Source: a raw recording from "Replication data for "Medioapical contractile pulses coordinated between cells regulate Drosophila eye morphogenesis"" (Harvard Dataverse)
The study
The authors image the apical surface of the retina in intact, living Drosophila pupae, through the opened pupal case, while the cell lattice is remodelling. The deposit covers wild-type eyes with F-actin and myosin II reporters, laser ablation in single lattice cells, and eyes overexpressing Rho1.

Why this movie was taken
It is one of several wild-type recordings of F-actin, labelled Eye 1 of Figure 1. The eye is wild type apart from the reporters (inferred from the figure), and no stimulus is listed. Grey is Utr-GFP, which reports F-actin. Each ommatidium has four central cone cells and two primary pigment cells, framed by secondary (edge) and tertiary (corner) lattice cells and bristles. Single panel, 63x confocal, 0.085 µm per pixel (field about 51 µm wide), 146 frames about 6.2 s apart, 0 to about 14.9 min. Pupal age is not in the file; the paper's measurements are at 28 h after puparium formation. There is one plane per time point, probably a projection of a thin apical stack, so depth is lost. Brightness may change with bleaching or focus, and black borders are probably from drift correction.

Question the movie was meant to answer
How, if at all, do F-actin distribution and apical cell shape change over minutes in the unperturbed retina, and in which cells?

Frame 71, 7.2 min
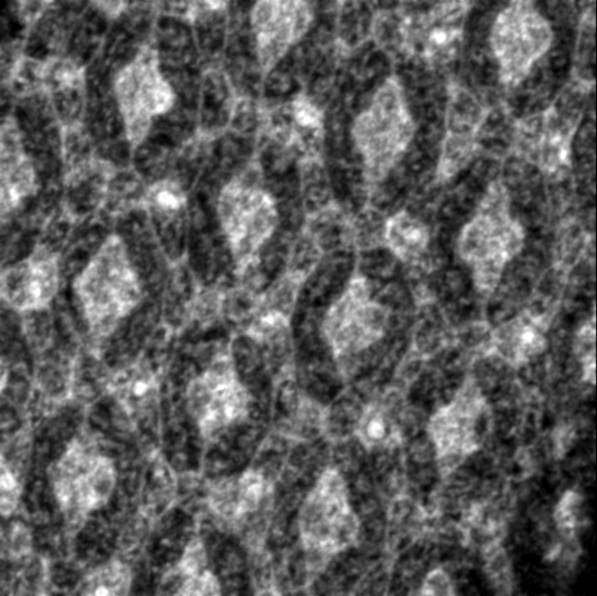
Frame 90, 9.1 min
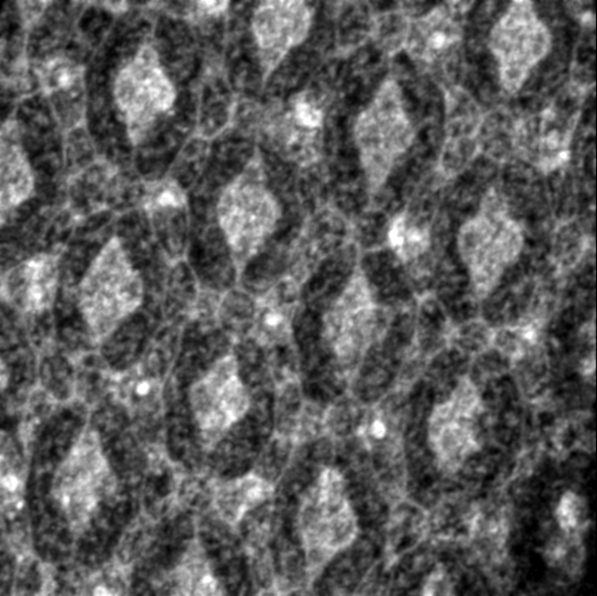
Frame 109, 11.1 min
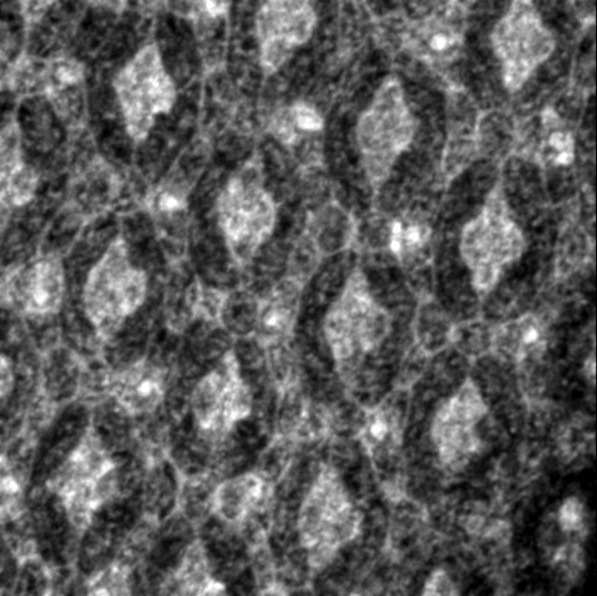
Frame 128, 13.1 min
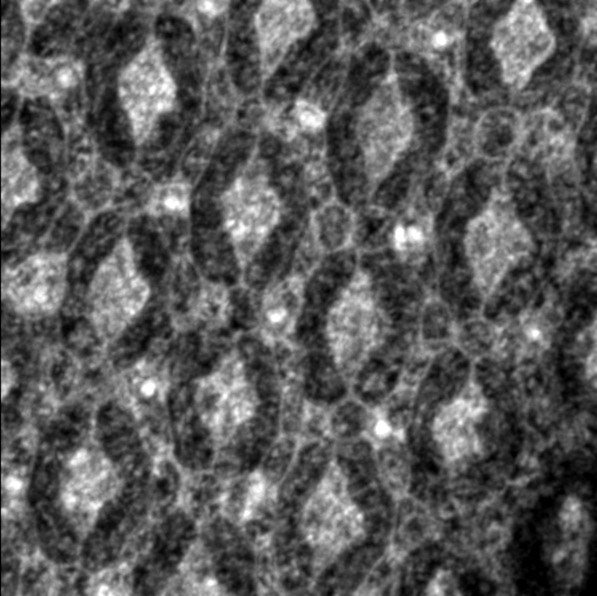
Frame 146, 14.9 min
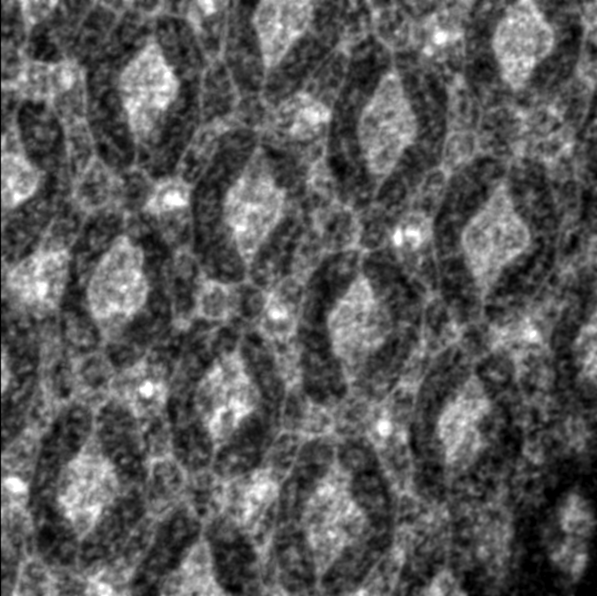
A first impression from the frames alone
Single cone cells lose and regain apical actin independently of their three partners. Seen: in the lower-left cluster a rounded dim domain with a brighter rim appears in the right-hand part at about 6-7.6 min, then largely fills. In the neighbouring cluster the left-hand part dims at about 10 min and stays dim, and a lower dark notch is plain by about 14 min. Inference: cone cells may regulate medial actin one by one, unlike the lattice-centred view of fluctuation. The rim suggests retained junctional actin around a thinned medial network. Cone-cone borders are poorly resolved, so overlap or a dip of one apex is possible.

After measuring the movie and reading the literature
Fly-eye cone cells can lose apical actin singly
In the developing fly eye, a patch the size of one central cone cell can lose most of its surface actin signal within minutes: strongly in 7 of 10 cell clusters with extra Rho1 but only 2 of 31 normal clusters, and in none of the 10 in the movie that prompted the claim.

What could not be tested comes first. These files have no junction marker and no depth, so neither 'one cell' nor 'less actin' is proven. A null test for independence between the four cone cells was not run, and the fixed-disc correlations do not support strict independence with Rho1.

The first reader reported that single cone cells lost actin in two clusters of one wild-type eye. In the lower-left cluster a rounded dim patch with a brighter rim is plain from about frame 56 to 84 and dips from 137 to 100 while the opposite lobe rises. Yet the spot was dim from the start and equally dim earlier. The neighbour's left lobe did not dim at 10 min; it was dim throughout. Neither swings more than other patches of that size, and 0 of 10 clusters here pass the strong-hole threshold. This movie alone does not carry the claim.

The other movies carry a narrower one. Strong holes occur in 2 of 31 wild-type clusters over three eyes, one marginal, and in 7 of 10 clusters over two Rho1 eyes; 5 of those 7 were seen as a rounded dark single lobe. In wild-type Eye 2 a cell-sized lobe falls from 156 to 50 with the surround flat, and is only partly restored at the end. In one Rho1 cluster followed closely, top and left lobes darken together, then the bottom, then the left again, each refilling within minutes.

Evidence against is substantial. The first strong spells in all 4 positive clusters of Rho1 Eye 3 peak near frames 57-63, so a shared tissue or focus event may trigger them. Lobes are positively correlated with Rho1, and whole-cluster variation rises more than lobe variation. In Rho1 Eye 1 peaks are at different times, which fits a shared event less well.

The best explanation is still medioapical contraction and relaxation in cone cells, shallow in wild type and larger with Rho1, not strictly one cell at a time. That Rho1 is the cause is inferred: contrast differs between movies and only five eyes were seen. The main rival is a cell apex leaving the thin projected slab, which the deposited single plane could turn into a dark domain; sharp outlines argue against it without excluding it.

The nearest paper opened, PMC8180261, already reports pulsatile medial myosin in wild-type cone cells and relaxation after RhoA loss. What is left is the cell-sized clearing of F-actin with a kept rim, and its frequency with Rho1. The source paper could not be read. Utr-GFP with E-cadherin and myosin in z-stacks, at matched settings, would decide.

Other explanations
Apex of a cell doming or dipping out of a thin projected slab, or a shared tissue movement (about 30% for the clear cases): for: one plane deposited, no z; four clusters of Rho1 Eye 3 peak together. Against: outlines and neighbours stay sharp and different lobes are hit; Rho1 Eye 1 clusters peak at different times (frames 58, 100, 146); surround flat in Eye 2.
Sub-cellular mesh turnover (about 45% for the main movie only): for: the SD is typical of any disc. Against: a cell-sized ring that keeps its place.
Fixed difference between cone cells (about 40% for the neighbour): for: dim from frame 1. Against as a full account: it swings 139 to 90.
Primary pigment cell over the cluster edge (about 15%; more for cluster E, whose right notch opens outwards): against: closed rims in Eye 2 and Rho1.
Blebs, damage or dying cells with Rho1 (about 15%): one persistent black hole in Rho1 Eye 1, frames 120-170, may be this; recovery elsewhere argues against.
Bleaching, whole-field focus change and drift in the main movie: rejected. Focus over the other movies was not measured.

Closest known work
PMC8180261 (opened in passages), nearest: live imaging shows 'pulsatile apical-medial meshworks of MyoII in the cone cells' in wild type; RhoA loss in cone cells relaxes them; single cone-cell areas measured every 5 min, then averaged over four ommatidia. Same: pulsing medial actomyosin and RhoA control in these cells. Left as new, if real: the F-actin view, near-complete clearing of one cell-sized domain with a rim, cell-by-cell timing, and its greater frequency with Rho1 overexpression.
PMC12848579 (opened in passages): reviews medial pulses in lattice and primary cells; cone-cell timing not in the passages read.
PMC5443664 (opened in passages): cone-cell shape from contractility and N-cadherin; the search words hit only the reference list.
Not opened: PMC10737437 (source), PMC8908789, Blackie 2020 (not returned by search; known only as cited).

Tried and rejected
Tests the claim needs and that could not be run, either because the data lack them or because no calls were left: junction marker or z-stack; myosin channel for the same cells; lobe correlation against a shuffled or position-matched null; focus measure and cross-cluster timing in the Rho1 movies; statistics by eye with matched contrast.
Analyses set aside: the first tracker followed cluster shape, so single-cluster correlations from a check are not used; the cluster E disc in a check fell at the edge and is not used; the Eye 2 opposite disc may slip off as the cluster narrows. Lobes in a check are fixed discs, not segmented cells. The hole metric takes the darkest disc in a central ellipse, so it favours finding holes and does not demand one cell; the same metric on wild type is the only control. A 90-s rhythm and a hand-over of contraction between cone cells were impressions, untested and not claimed.
Processing: gamma 0.85 and smoothing make depths approximate; 3-frame averaging in the metric shortens nothing seen here, and the holes are visible in single frames. Projection could produce them (see rivals).

